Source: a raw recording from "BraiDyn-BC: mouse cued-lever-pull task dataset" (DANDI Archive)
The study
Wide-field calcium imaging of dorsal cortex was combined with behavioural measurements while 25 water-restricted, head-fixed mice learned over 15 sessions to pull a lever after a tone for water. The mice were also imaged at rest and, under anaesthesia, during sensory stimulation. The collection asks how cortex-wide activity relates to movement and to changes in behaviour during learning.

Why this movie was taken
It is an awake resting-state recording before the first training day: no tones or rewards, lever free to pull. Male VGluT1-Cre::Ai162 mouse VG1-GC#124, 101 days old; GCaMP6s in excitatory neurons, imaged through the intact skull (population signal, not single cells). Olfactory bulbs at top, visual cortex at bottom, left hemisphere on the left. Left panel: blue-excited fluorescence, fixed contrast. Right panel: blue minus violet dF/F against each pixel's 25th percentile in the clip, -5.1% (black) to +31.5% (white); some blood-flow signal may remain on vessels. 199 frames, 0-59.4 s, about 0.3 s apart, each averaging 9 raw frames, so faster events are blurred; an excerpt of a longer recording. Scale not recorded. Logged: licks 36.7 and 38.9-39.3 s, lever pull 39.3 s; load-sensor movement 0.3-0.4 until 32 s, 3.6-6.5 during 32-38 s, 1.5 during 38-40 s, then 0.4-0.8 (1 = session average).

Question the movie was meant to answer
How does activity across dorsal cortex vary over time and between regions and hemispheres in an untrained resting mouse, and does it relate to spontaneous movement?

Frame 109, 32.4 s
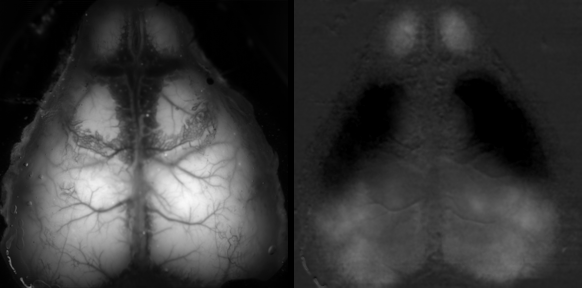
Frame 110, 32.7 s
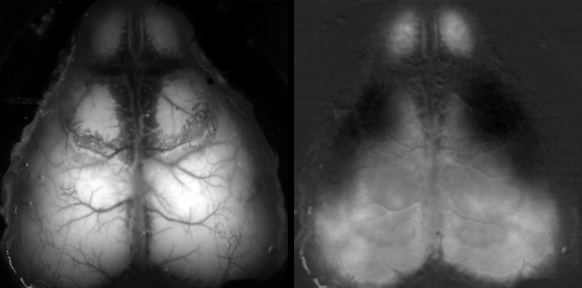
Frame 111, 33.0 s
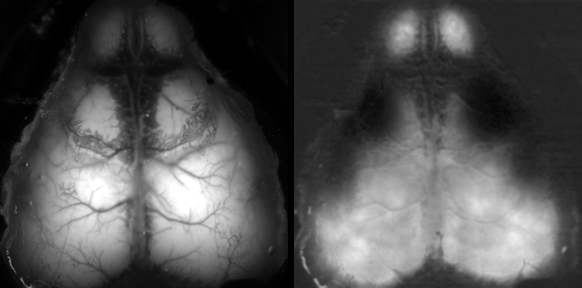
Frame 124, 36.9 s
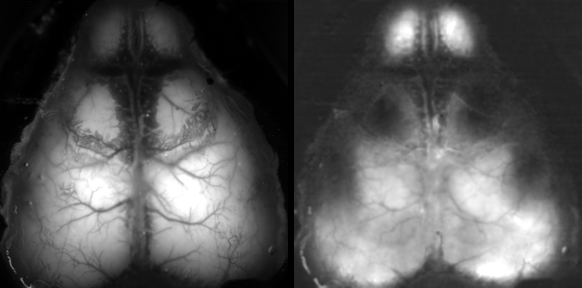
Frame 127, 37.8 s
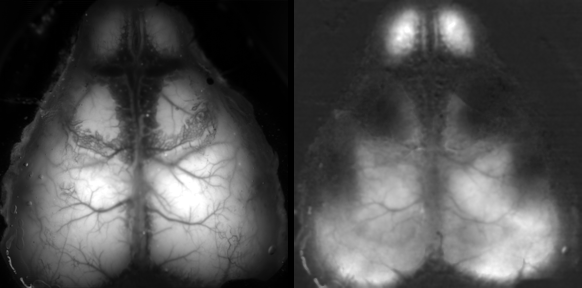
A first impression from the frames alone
Sensorimotor bouts vanish for about 10 s around movement, and the apparent recovery may be partly borrowed light. Seen: the network hits the floor at 32.1-32.4 s, lifts in the very frame (32.7 s) in which posterior cortex and even the midline sinus brighten, then sits near baseline without a bout until 41.1 s despite body movement and licks. Inference: scattered light and the violet correction may have raised this region, so true suppression could have lasted longer than the displayed deep trough. The floor is also clipped, hiding its depth. It is unexpected that sensorimotor cortex would be quiet while the animal moves. A 6 s pause without logged movement shows that movement is not the only route to such pauses.

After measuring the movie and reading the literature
Front-side cortex stops fluctuating during long movements
In this mouse the front-side cortex swings strongly at rest, dips for about a second as a long movement begins, and then fluctuates less during it without staying deeply suppressed; a matching state change is already described in wide-field studies.

Tests that could not be run come first: this session has no pupil or video record, and there are no spikes, raw violet images or measured point-spread function. The cause is therefore inferred.

While this mouse sits still, anterolateral cortex on both sides swings by about 10% every few seconds. At about 32 s a long body movement begins, bulbs, visual and trunk cortex brighten, and the swings shrink. The first reader saw that correctly. A long, deep silence masked by borrowed light is not what the pixels show.

The right panel is clipped, so I recovered unclipped blue fluorescence from the left. The trough is about -7%, only slightly deeper than resting troughs of -6.3 to -5.6%. During 33-41 s fluctuation is lower than in any other equal window (SD 1.23 vs median 2.13), including 0 of 6 non-overlapping ones. The mean is mid-range, +2.5%, and small rises occur near the licks and pull.

Scattered light is real but limited. Off-brain extrapolation gives 0.2-0.3%; the least-rising frontal pixels allow a coupling of about 0.12. At that coupling the plateau mean falls to the 21st percentile, so mild lowering is not excluded and the reader is partly right. A deep trough lasting several seconds needs about 0.3-0.4. The region also climbs to 37 s while visual blue declines. The violet correction works against the proposal, lowering the plateau by 1-3%. The variance drop is in blue alone; averaging over 0.3 s hides faster bouts.

Across six movies, fluctuation is lowest in 4 of 11 movement episodes: 4 of 4 lasting at least 6 s and 0 of 7 shorter ones. That split was made afterwards. In one of the four, visual cortex flattens too. Load against fluctuation is significantly negative in 1 of 6 movies, and in this mouse's trained sessions the mean rises with movement. None of the three other long episodes has a low mean. The 4-9 s pause is low but not unusually flat, and starts with a bulb and visual rise.

The best explanation, about 75%, is a known change of state: high-variance rest giving way to a steadier active state during sustained movement. PMC10592480 reports it for anterior lateral frontal cortex: high variance at rest, falling before and during locomotion, with minimal net activation. PMC7758730 links reduced slow fluctuation to engagement. The passages I read in the data paper do not discuss it. What remains is whether movement onset triggers the brief dip; two events in one clip cannot settle that.

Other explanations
1. Suppression outlasts the trough but is hidden by posterior light (first reader).
For: off-brain background rises (83 to 97 counts), so some glare is real; at the bound below, the plateau mean falls to the 21st percentile, so a mild lowering is not excluded.
Against a long deep suppression: glare fitted off-brain predicts only 0.2-0.3% in AL (rough fit); the least-rising frontolateral pixels rise 1.6-2.2% at frame 113 against 17.5% in visual cortex, a coupling of about 0.12 or less if local signal was not falling. Time below -4.5% stays 0.9 s at 0.10, 1.2 s at 0.15, 3.0 s at 0.3, 5.7 s at 0.4. AL rises from 33 to 37 s as right visual blue falls from about 26 to 22%. Variance rank is unchanged at all couplings to 0.2. Mild lowering about 30%; long deep suppression about 5%.
2. Violet correction raised the region.
Against: blue minus corrected is +0.8 to +2.7% from 110, so the correction lowers the plateau; at 107 it raises the trough by 1.2%. It shrinks the recovery. About 2%.
3. Motion artefact.
For: frame-to-frame change peaks at frame 110 (0.83 vs about 0.5).
Against: residual shift about 0.1 px and steady; areal borders. About 3%.
4. Chance low-variance stretch in a one-minute excerpt. For: only 6 independent comparison windows here. Against: 3 further long episodes. About 10%.

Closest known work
Nearest: PMC10592480 (opened in passages): wide-field calcium imaging in awake mice; anterior lateral frontal cortex has high variance at rest, falling from more than 2 s before locomotion onset, low during locomotion, returning after, with minimal net activation. Same region and variance change. Differs: locomotion, many events, pupil and whisking measured; here head-fixed body movement. Left as new: at most the 1 s dip at onset, which the passages read do not mention.
PMC7758730 (opened in passages): 3-6 Hz wide-field power falls globally with task engagement, largest in somatomotor cortex. Differs: engagement, faster band.
PMC10120783 (opened in passages): activation and connectivity around spontaneous versus motorised locomotion. Differs: no AL variance pause in the passages read.
PMC7647397 (not opened, abstract): simulated wide-field scatter; deep sources may spread 3-4 mm. Bears on rival 1 only.

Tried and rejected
Recovered blue dF/F from the left panel to get behind the clipped floor. Fitted glare kernels to off-brain pixels; rough (best residual 6.2 vs signal RMS 12 counts), so I added a lowest-rise bound and a subtraction sweep. Load against AL SD fails as a general rule (1 of 6 movies). Lag correlation of bulb with AL at rest, about -0.47 at -2 frames as coded; direction not relied on. Phase-correlation motion check. Filter widths, ROI shifts, non-overlapping windows, visual control ROI. Movement onset could not be timed within its 2 s load bin.
Processing: averaging 9 raw frames (0.3 s) hides faster bouts and could not be undone here; the clip-wide 25th percentile shifts zero but not variance; clipping hides trough depth; the one-minute excerpt limits comparison windows. Subtraction is not the cause of the variance drop, which is present in blue alone.

